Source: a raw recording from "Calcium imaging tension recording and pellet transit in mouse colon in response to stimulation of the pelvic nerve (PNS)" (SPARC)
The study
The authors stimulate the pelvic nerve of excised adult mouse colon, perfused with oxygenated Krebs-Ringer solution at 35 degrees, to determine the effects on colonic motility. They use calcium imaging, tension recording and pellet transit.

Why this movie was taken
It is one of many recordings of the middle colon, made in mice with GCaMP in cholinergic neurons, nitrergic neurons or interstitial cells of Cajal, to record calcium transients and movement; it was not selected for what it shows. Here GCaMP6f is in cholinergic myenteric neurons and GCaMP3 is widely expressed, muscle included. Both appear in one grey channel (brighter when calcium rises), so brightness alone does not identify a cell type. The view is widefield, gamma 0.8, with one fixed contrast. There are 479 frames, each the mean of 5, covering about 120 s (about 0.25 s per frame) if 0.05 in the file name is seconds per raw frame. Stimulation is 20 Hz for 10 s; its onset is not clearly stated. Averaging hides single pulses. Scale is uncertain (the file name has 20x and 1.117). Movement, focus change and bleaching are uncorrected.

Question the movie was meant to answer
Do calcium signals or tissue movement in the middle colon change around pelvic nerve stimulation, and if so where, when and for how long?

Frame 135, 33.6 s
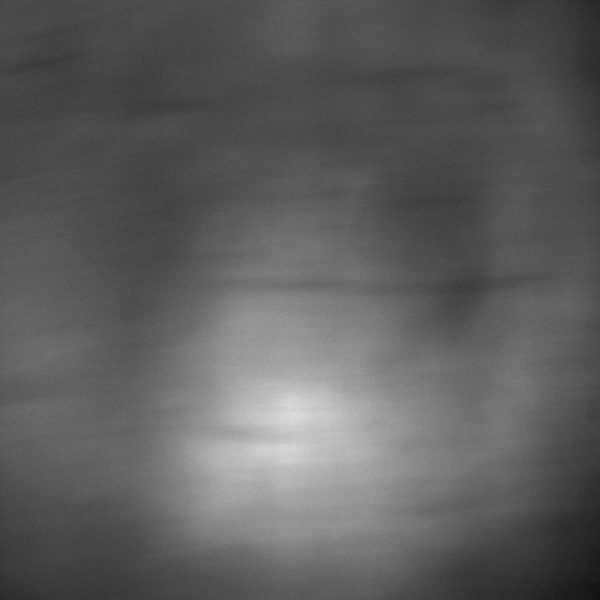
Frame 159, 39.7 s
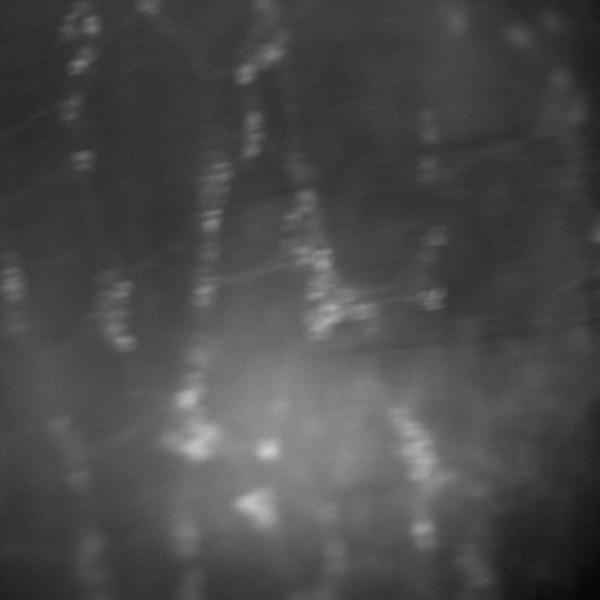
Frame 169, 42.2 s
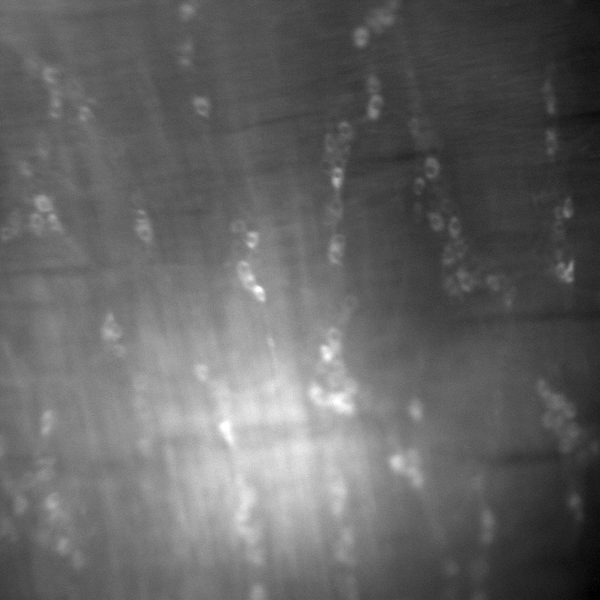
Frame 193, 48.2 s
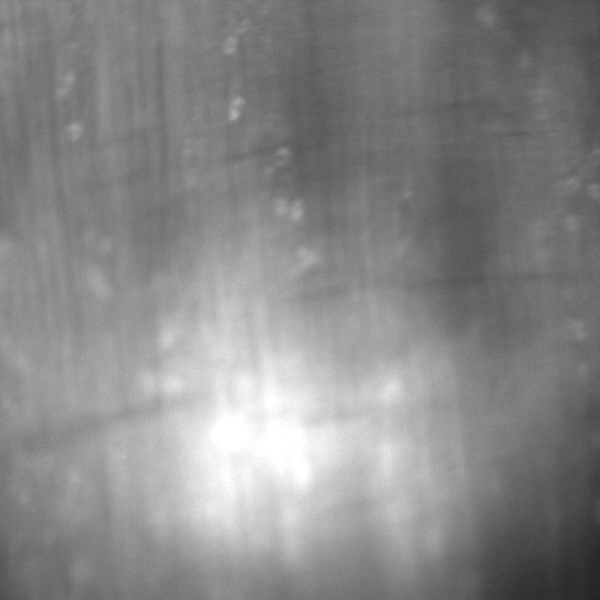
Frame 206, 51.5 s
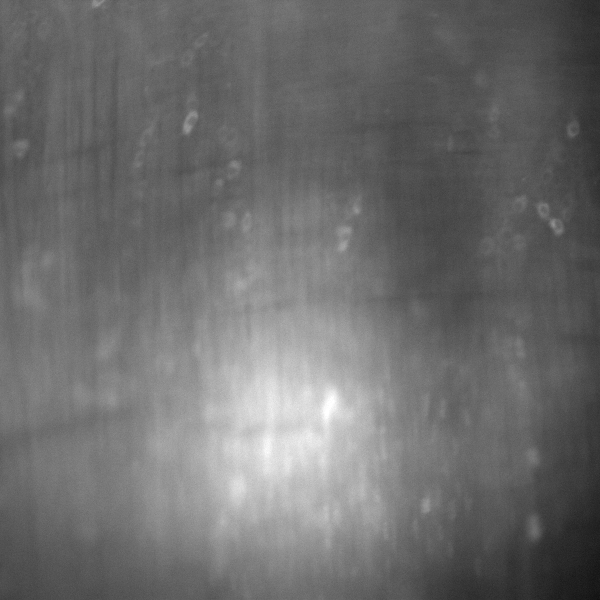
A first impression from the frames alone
The response may have an 'on' phase and an 'off' phase about 10 s apart, the length of the stimulus train. Seen: the wall is hauled from about 32 s. Neurons are bright from 36 to 42 s. Muscle signal falls almost to rest at about 39 to 41.5 s although neurons are still bright (39.7 and 40.9 s). Circular-axis fibres then light up abruptly at 41.7 to 42.2 s and contract for many seconds while neurons fade. Established: 20 Hz is given for 10 s, and enteric inhibition can be followed by rebound excitation. Inference: if the train began near 32 s, the circular contraction starts at about its end. The haul could be the response during stimulation, and the circular contraction a rebound after nitrergic or purinergic inhibition. The background does not predict this split. Stimulus timing is unmarked, so the 10 s match could be chance, and focus moves between layers.

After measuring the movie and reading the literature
Pelvic nerve triggers a two-wave colon contraction
In four of four recordings, a ten-second pelvic nerve stimulus was followed by a first pull and brightening of the colon wall, a drop in the muscle signal at about the time the stimulus should have ended, and then a second, larger muscle response two to five seconds later, but whether the end of the stimulus causes it is untested.

What cannot be tested comes first. Every movie has a single 10 s train, no trigger log and no drug, so a contraction set off by the end of the train cannot be told from one that follows its start by a fixed delay.

The two-part response itself is there in 4 of 4 movies with muscle GCaMP. In the main movie the wall moves from 31.6 s, brightness rises from 62 to 102, returns to 63 at 40.4 s and climbs again past 41.9 s to 129. Around 34 tracked cells, background falls from 113 to 67 and recovers to 119 while cell contrast holds at 40-43. The two peaks appear in 16, 13, 15 and 16 of 16 regions, against 4 and 3 in the two nNOS movies, and troughs exceed any pre-stimulus fluctuation, narrowly in one movie. The muscle returns to rest in only 2 of 4, and ganglia are plainly bright in the dip in 3 of 4. The first phase is not purely longitudinal: circular-axis fibres show in it.

Averaging five raw frames (0.25 s) cannot make or erase events lasting seconds, and undoing the gamma leaves the dip unchanged. Widefield projection and focus are more serious: layers are summed, and sharpness varies with brightness. At matched focus the first peak is brighter than the trough in 12/12, 15/16 and 22/22 pairs in three movies, but the main movie offers no matched pair. In two movies local background near cells did not show the early dip.

The lab's paper, PMC11937701, puts pelvic stimulation at 30 s, so the nominal train is 30-40 s, not the guessed 32-42 s. The first phase starts to fall at 38.4-39.7 s and is half gone by 39.2-40.4 s; the second begins 1.9-4.7 s after nominal end, or 11.9-14.7 s after onset.

Favoured, and inferred: the published programme of an early distal pre-contraction that pulls the middle colon, then a large propagating contraction; after direct distal stimulation that starts at 10.6 +/- 2.6 s. An off-response remains possible, about one in five: all four onsets follow the train, and the first phase fades close to its end. Against rebound from inhibition, the muscle was excited late in the train and never fell below rest.

New beyond the paper, in the passages read, is the muscle-calcium time course for pelvic stimulation. Its cause is untested.

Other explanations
1. Off-triggered or rebound circular contraction (about 20%). For: 4 of 4 second onsets follow nominal train end; neurons bright in the dip in 3 of 4; post-stimulus contraction is reported in the lab's paper for oral EFS (11 of 16). Against: muscle is excited, not inhibited, in the later part of the train; no clear undershoot in 0 of 4 (none falls below rest); the dip is incomplete in 2 of 4; spread of second onset (2.8 s) is not tight.
2. Directly driven first phase that stops with the train, then an independent motor complex (about 15%; a blend of the favoured and rival 1). For: half-falls at 39.2-40.4 s. Against: first rise is late and variable (33.6-38.4 s); the displacement turns back at about 35.5-38.5 s, before 40 s.
3. One contraction with LM then CM calcium (about 5%). Against: circular-axis fibres already in phase one; long gap.
4. Focus, motion or uneven light as the main cause (about 5%). Against: brightness is higher at first peak than in the trough at matched focus index in 12/12, 15/16 and 22/22 frame pairs (other2, other3, other4). For: no matched pair exists in the main movie; brightness and focus index correlate at -0.57 to -0.74 in those three; a matched-focus difference also appears in nNOS 22_0525 (6/6, but only 93.3 vs 91.0).

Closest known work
Nearest: PMC11937701 (opened, large parts read). Same: preparation, stimulus, pre-contraction followed by a propagating contraction, early cholinergic activity, LM-before-CM order. Left as new: the muscle-calcium time course after PNS in the middle colon, with a trough near nominal train end while ganglia are bright, and a second onset after the train in 4 of 4 movies.
PMC6416298 and PMC5900014 (both opened for keywords only): inhibitory control of ICC calcium in colon and small intestine; 'rebound' not matched in either.
PMC9837477 (search opening only): sympathetic stimulation, guinea pig colon. Rebound excitation after inhibitory nerve stimulation is general established knowledge; I opened no paper showing it for PNS.

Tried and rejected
All measurements that went against the reading:
- The main movie has no focus-matched pair of frames between first peak (index 0.56-0.65) and trough (0.51-0.52), so my earlier visual claim of matched blur there is withdrawn.
- In other2 and other4 the stabilised background near cells stays flat during the early dip (about 115-122 from 40.7 to 42.7 s) and moves later; ROIs travel through uneven light.
- Return to rest is incomplete in 2 of 4; other3's dip barely exceeds its own pre-stimulus maximum (12.4 vs 9.5).
- The fall begins before nominal train end in 4 of 4 (10% fall at 38.4, 39.2, 39.7, 39.2 s).
- nNOS 22_0525 shows a small dip and rise without a muscle indicator. Contrast is set per movie, so percentage swings across movies are not strictly comparable.
- Neuronal timing of the train at 30-31 s was inconclusive; nothing clear in other3, other4.
Saturation is at most 2.4% near 49 s. Undoing gamma leaves the dip unchanged (97, 69, 56, 95%). Kit movies not opened (five-movie limit).

